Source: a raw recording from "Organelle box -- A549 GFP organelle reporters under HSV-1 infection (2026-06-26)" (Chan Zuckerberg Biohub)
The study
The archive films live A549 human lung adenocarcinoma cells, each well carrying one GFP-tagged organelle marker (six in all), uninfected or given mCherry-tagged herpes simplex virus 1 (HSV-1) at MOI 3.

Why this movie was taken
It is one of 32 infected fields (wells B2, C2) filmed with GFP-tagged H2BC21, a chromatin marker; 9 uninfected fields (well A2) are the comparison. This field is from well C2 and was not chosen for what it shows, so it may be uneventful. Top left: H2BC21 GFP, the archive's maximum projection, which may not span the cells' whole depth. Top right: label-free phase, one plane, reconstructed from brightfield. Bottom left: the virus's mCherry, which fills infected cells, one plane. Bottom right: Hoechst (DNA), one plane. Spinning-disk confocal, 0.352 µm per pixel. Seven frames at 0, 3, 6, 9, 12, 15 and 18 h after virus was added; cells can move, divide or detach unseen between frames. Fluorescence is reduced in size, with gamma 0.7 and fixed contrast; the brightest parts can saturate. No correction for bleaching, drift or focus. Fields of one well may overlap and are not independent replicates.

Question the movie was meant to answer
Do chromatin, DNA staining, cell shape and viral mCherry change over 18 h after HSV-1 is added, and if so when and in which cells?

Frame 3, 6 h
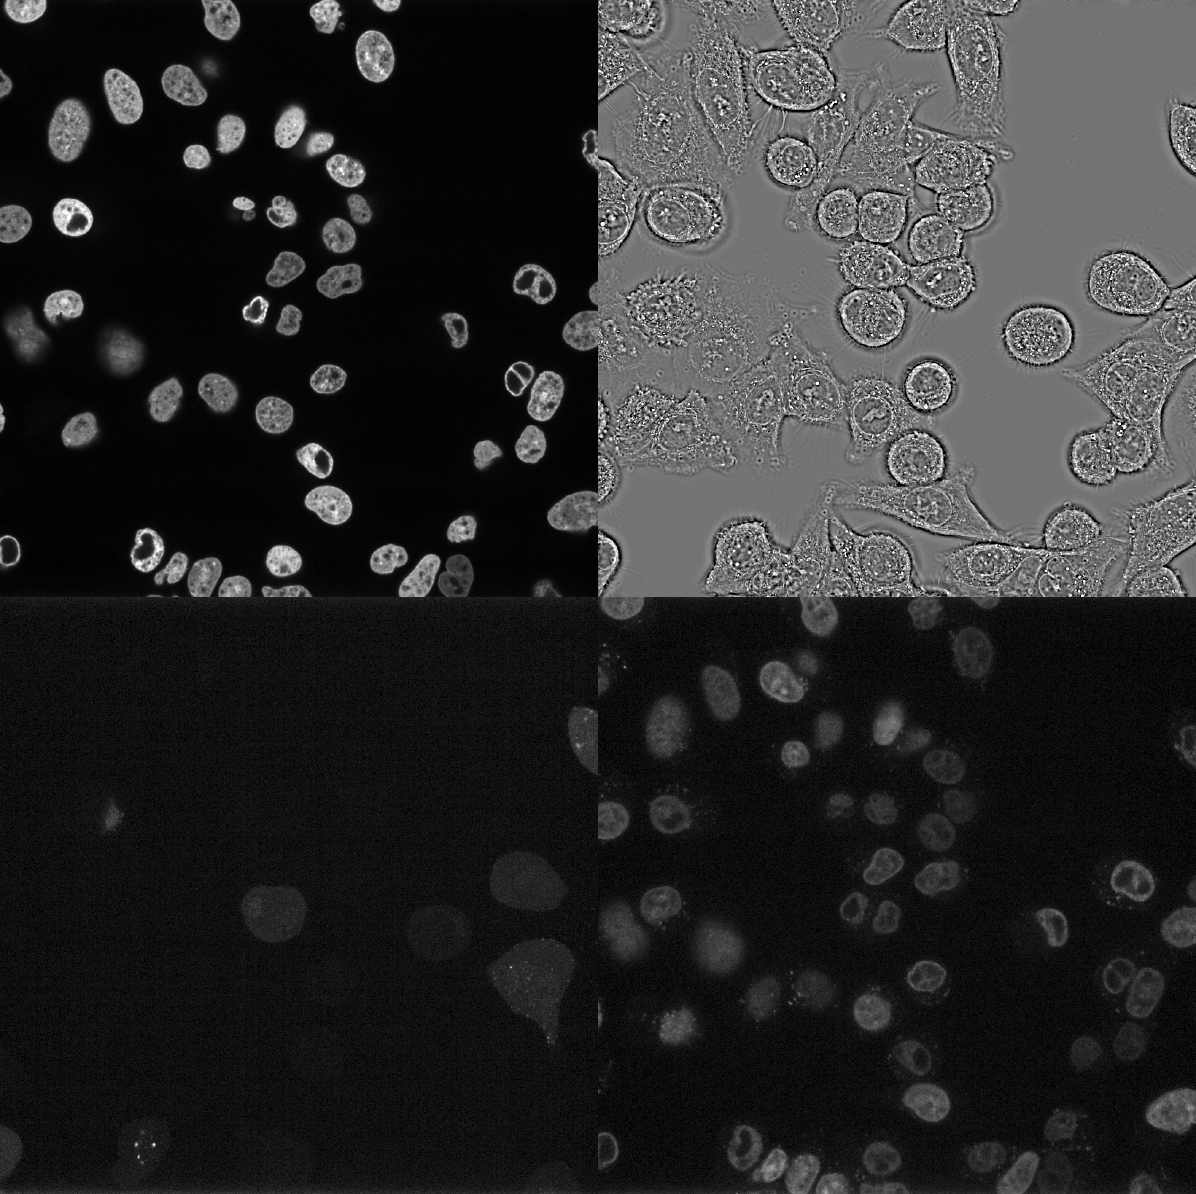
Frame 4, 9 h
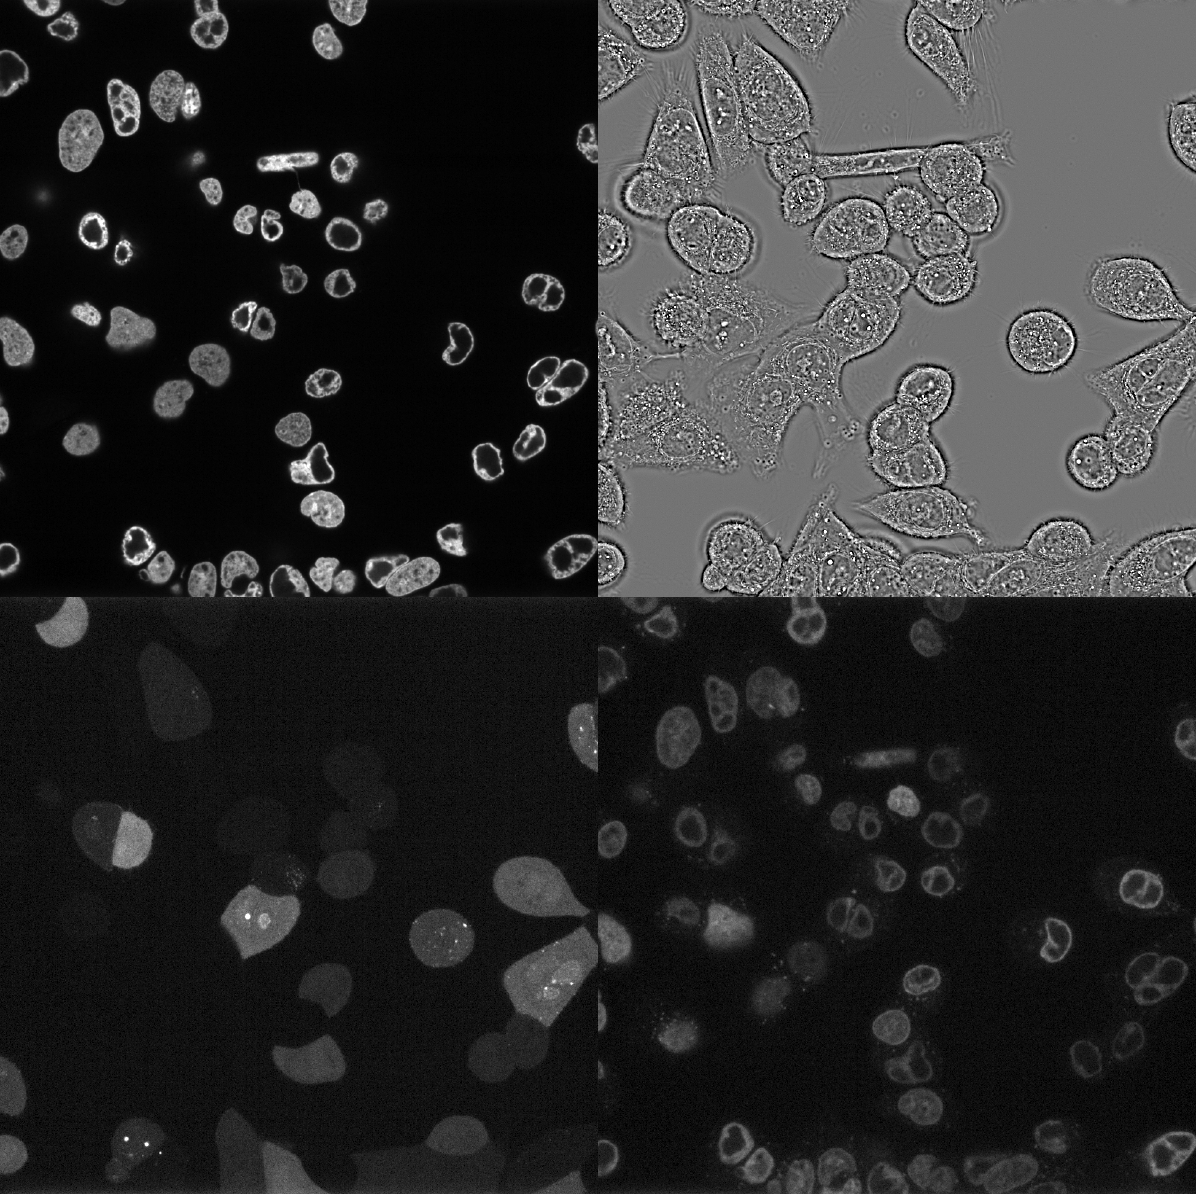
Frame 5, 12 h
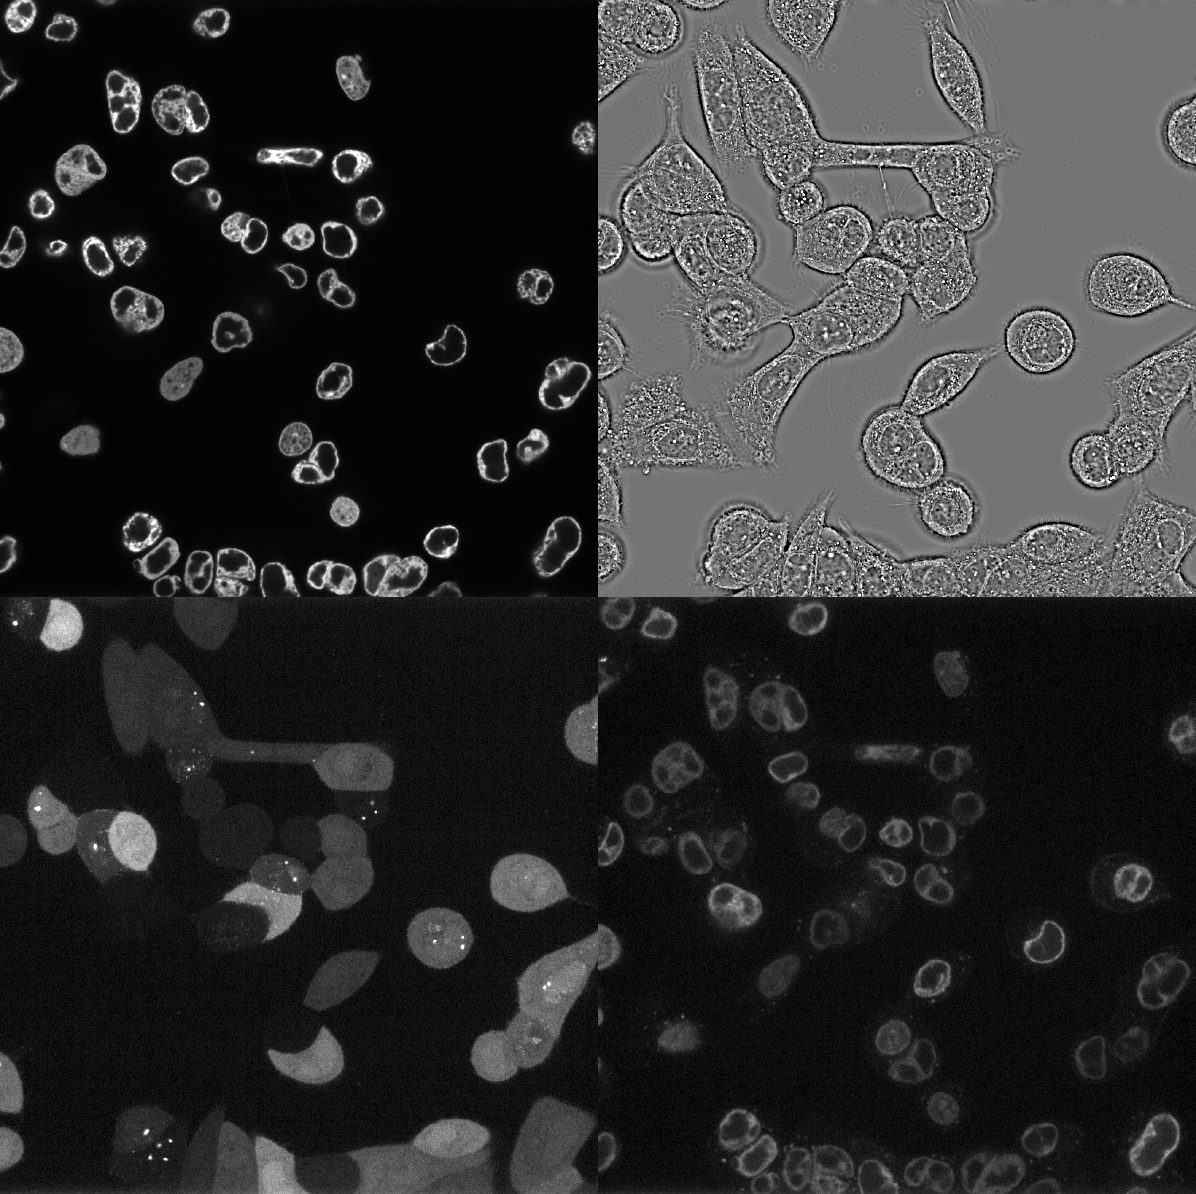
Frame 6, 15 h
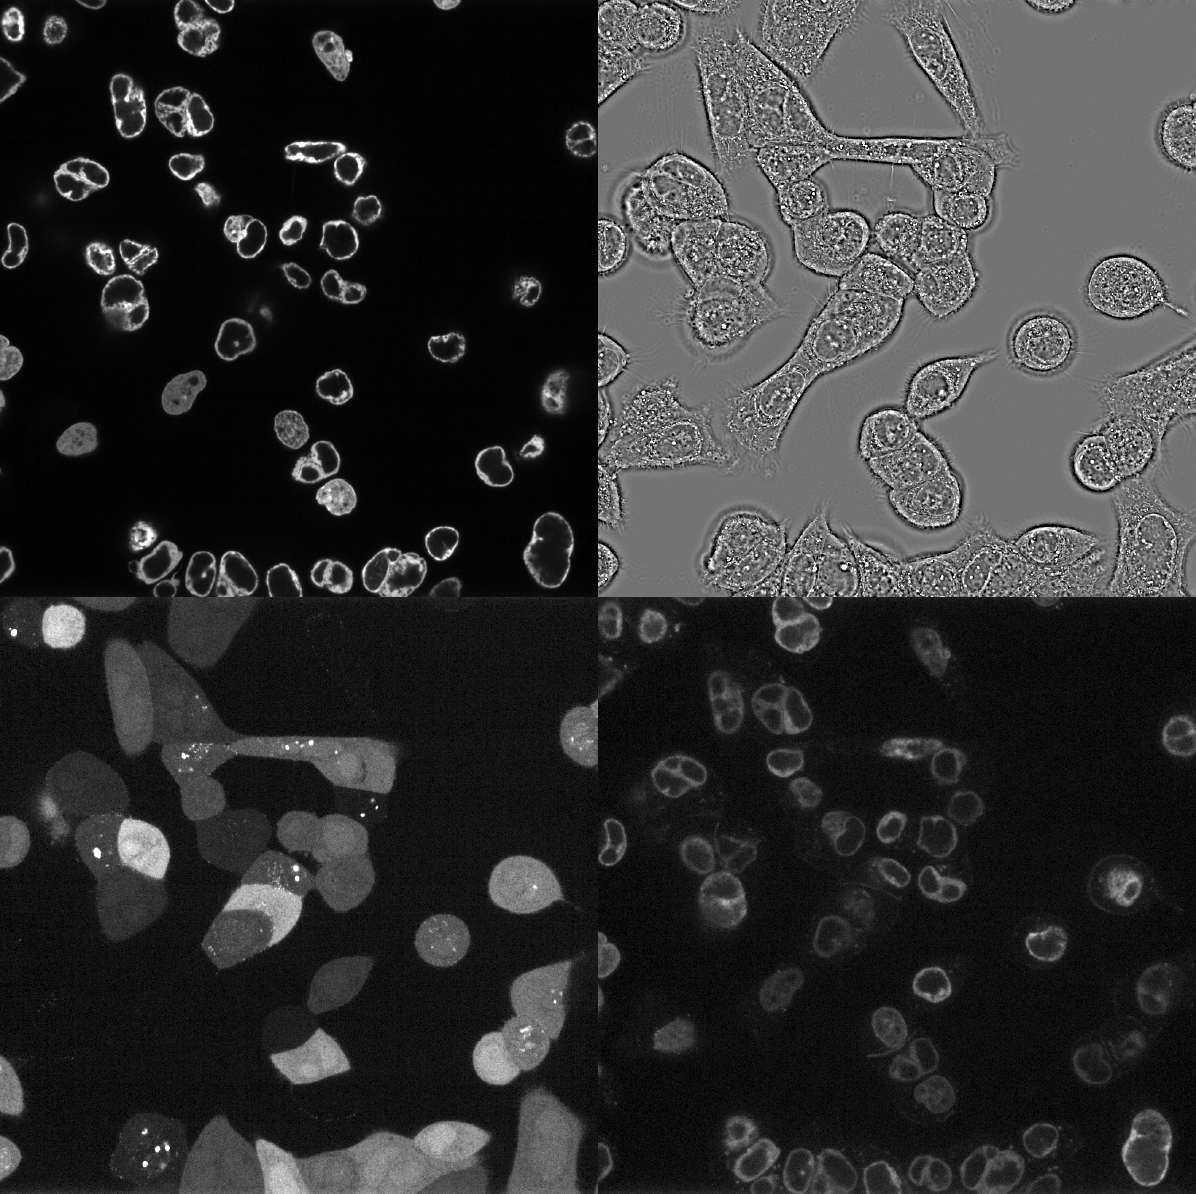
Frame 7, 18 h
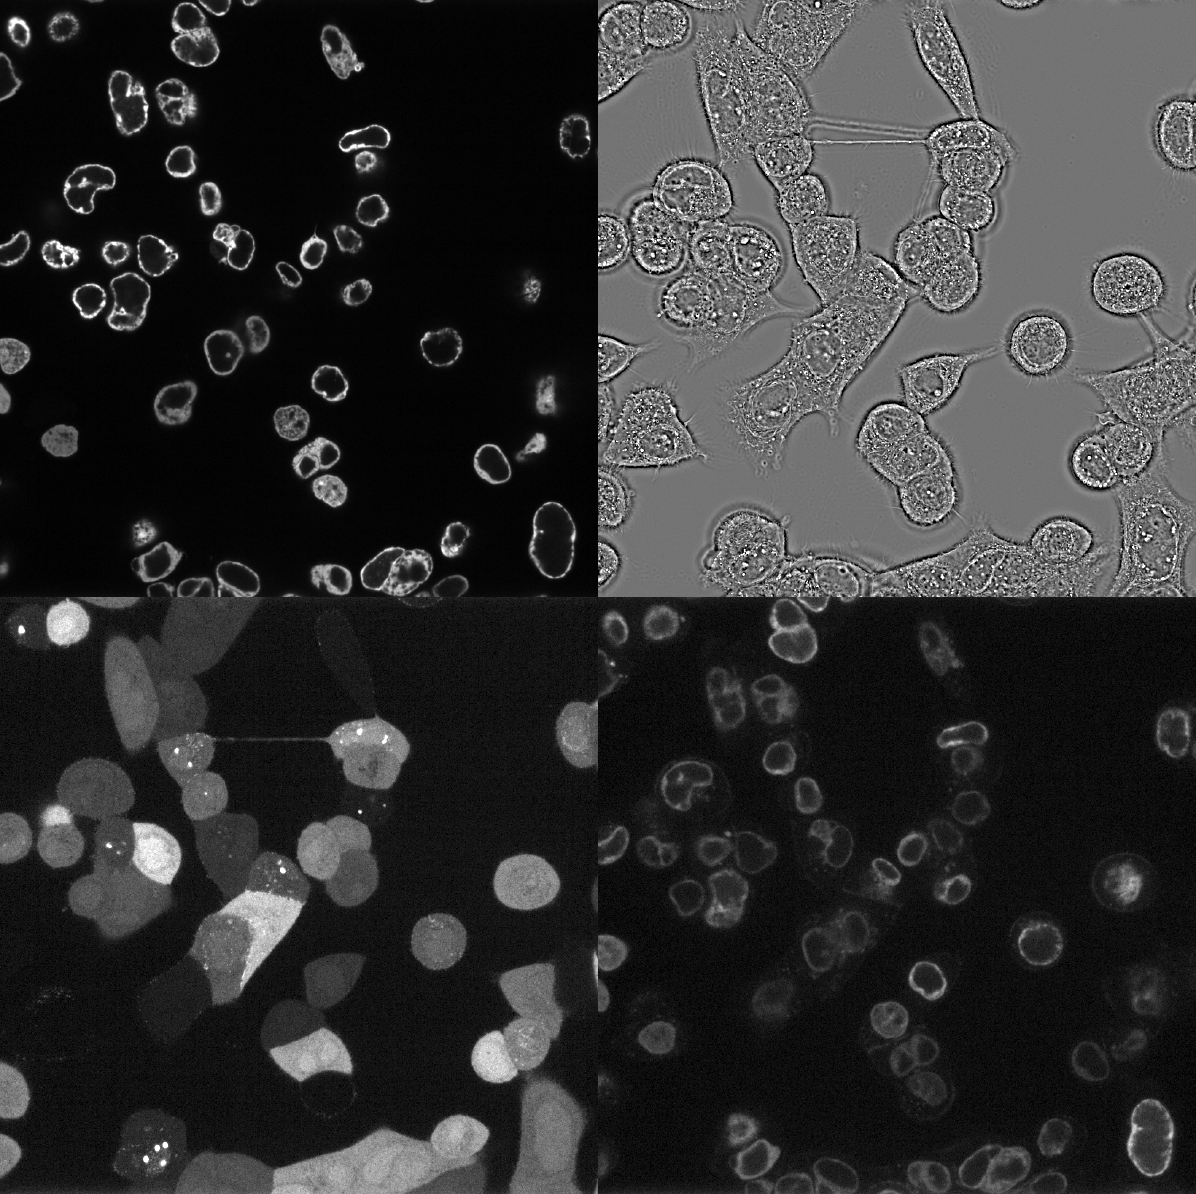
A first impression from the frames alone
Two nuclei that seem to share one cytoplasm stay out of step for about 9 h. From 9 h one daughter nucleus is hollow, with its H2BC21 reduced to a rim. The nucleus pressed against it stays dense through 12 and 15 h and is only partly chambered at 18 h, although faint mCherry fills the outline evenly. If the cytoplasm is really shared, viral proteins made from one nucleus should reach both, so the delay suggests that clearing depends on viral genomes present inside that nucleus. The cell probably divided soon after virus was added, so incoming genomes could have gone to one daughter only (guess). The fused-looking pair at the field edge behaves differently: one nucleus is hollow and one textured at 6 h, and both are hollow by 9 h. The faulty division may also have left the slow nucleus small, aneuploid or less permissive.

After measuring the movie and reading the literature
Joined daughter nuclei respond to herpes hours apart
In one herpes-infected cell that divided around 3 h and whose two daughters then appear to have rejoined, one nucleus was already emptied of central chromatin at 9 h while its neighbour stayed filled until at least 15 h, although both seem, without proof, to sit in the same cytoplasm.

What cannot be tested comes first: there is no membrane marker, bleaching, 3D stack or viral genome label here. Shared cytoplasm is inferred, and the cause of the lag is untested. The case is one cell.

HSV-1 replicates in the nucleus, and as its compartments grow host chromatin is pushed to the rim (reviewed in PMC13757682). Here this makes an H2BC21 nucleus look hollow; none of the nuclei shown in the one uninfected field opened does so.

The pair is real. A cell in mitosis at 3 h gave two nuclei. From 9 h, on 4 of 4 frames, one is hollow and its neighbour is not. At 12 h central GFP is 0.535 against 0.020; at 18 h 0.379 against 0.029. Hoechst, a single plane, differs about threefold to fourfold the same way, so projection alone did not make it. By 18 h the slow nucleus is smaller and chambered.

The first reader missed one fact. At 6 h the daughters are two separate round cells. The right nucleus already has a small cavity; the left is compact, with small extra bodies beside it. By 9 h there is one outline. The daughters seem to have rejoined, and the mismatch probably predates this.

Do they share cytoplasm? mCherry is equal within about 5% on four frames while rising fourfold, and phase shows no line. Two pairs of separate cells in one outline show steps, a seam or a line; one runs 2.66, 1.65, 1.12, 0.84. Against this, a seam-depth score did not tell the target from those pairs, and sisters may match by chance. Sharing is likely, not shown.

Of five boundary-free two-nucleus outlines followed in four infected movies, only this one stays filled versus hollow beyond one frame. One other is chambered versus hollow for two frames; two are mismatched at one frame only, one of these probably before sharing; one is in step. At matched mCherry, poorly cleared nuclei are not rare (3 of 11 at 15 h, rough), so the contrast is the finding, not the slow nucleus.

Why the lag? Few genomes start replication (PMC6546242), and mitosis can stop viral expression (PMC5676043, the nearest paper). Mitotic damage is equally plausible: uninfected multinucleated cells show differences between compartments (PMC8035210). But at 9 h the two nuclei have similar area and DNA, which weakens a small or DNA-poor nucleus as the cause. Compression may add later.

No paper comes with the dataset, and ten abstract searches found no direct precedent. Observation confirmed; nucleus-specific difference in one cytoplasm about 0.65; genome dependence about 0.25. The archive's 3D stacks are the cheapest next test.

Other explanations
1. Two separate cells pressed or stacked together. FOR: such pairs are common here in one round outline; seam score does not exclude it. AGAINST: the two measured examples show steps, a seam or a phase line; this pair shows none over four frames. About 0.3.
2. Cavity in L hidden by the projection. AGAINST: single-plane Hoechst is filled too. A cavity off that plane remains possible. About 0.05.
3. Mechanical: swollen R compresses L and slows it. FOR: R indents L at 12-18 h. AGAINST: L was unhollowed at 9 h when the nuclei were still apart. Contributory, about 0.1.
4. Mitotic damage makes L unresponsive. FOR: extra bodies beside L at 6 h; compartment differences in uninfected multinucleated cells (PMC8035210). AGAINST: R is lobed too yet hollows; area and DNA of L and R are similar at 9 h. About 0.3.
5. Unequal viral genomes. FOR: few genomes start expression per cell (PMC6546242), and mitosis can stop viral expression (PMC5676043). AGAINST: no genome was seen. About 0.35.
6. Simple timing: R only started earlier. FOR: R had a cavity at 6 h, before joining; the edge pair evens out by 9 h. AGAINST: the lag lasts at least three frames.
Rivals 3-6 concern cause and overlap; they are not exclusive of each other.

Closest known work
Nearest: PMC5676043 (opened, find passages): live HSV-1 infected cells; 70% of cells dividing after infection make no more reporter after mitosis; authors suggest silencing or genomes left in the cytoplasm. Same: mitosis during infection disturbs progress. Left as new: two daughter nuclei apparently in one cytoplasm, compared by chromatin, one case.
- PMC6546242 (opened): few incoming genomes start replication compartments, most from single genomes. Same: a basis for chance differences. Differs: does not compare nuclei in one cytoplasm in the passages read.
- PMC8035210 (opened): uninfected multinucleated cells; protein levels and transcription differ between compartments. Same: nuclei in one cytoplasm differ after mitotic error. Differs: no virus.
- PMC5671993 (opened): onset of HSV-1 expression varies by over 3 h between cells; authors favour a nuclear source. Differs: between cells.
- PMC13757682 (opened) reviews, and PMC5378911 (abstract only) reports, chromatin marginalisation, which hollowing is expected to be. Differs: no nucleus pairs.

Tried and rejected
- Automatic segmentation and clearance score over five movies: merges touching rims, including this pair from 12 h, so hand-placed centres were used; counts in a check are rough.
- mCherry seam depth as a membrane test: failed to separate known pairs (0.69-0.98) from the target (0.86-0.96).
- mCherry ratios in pairs with bright nuclear spots or badly placed centres (main x 180 y 110: 0.84, 0.51, 0.75; edge pair 1.17, 0.82; field_B_2_13 0.43, 0.92, 0.82): not used as continuity tests, and they do not support sharing in those pairs.
- Nuclear areas and summed DNA at 15-18 h: split wrong, discarded.
- Saturated-blob mitosis finder: missed the main mitosis at 3 h and flagged infected nuclei, so not used.
- Literature: ten abstract searches found no report of HSV-1 nuclei out of step in one cytoplasm; weak evidence of absence.

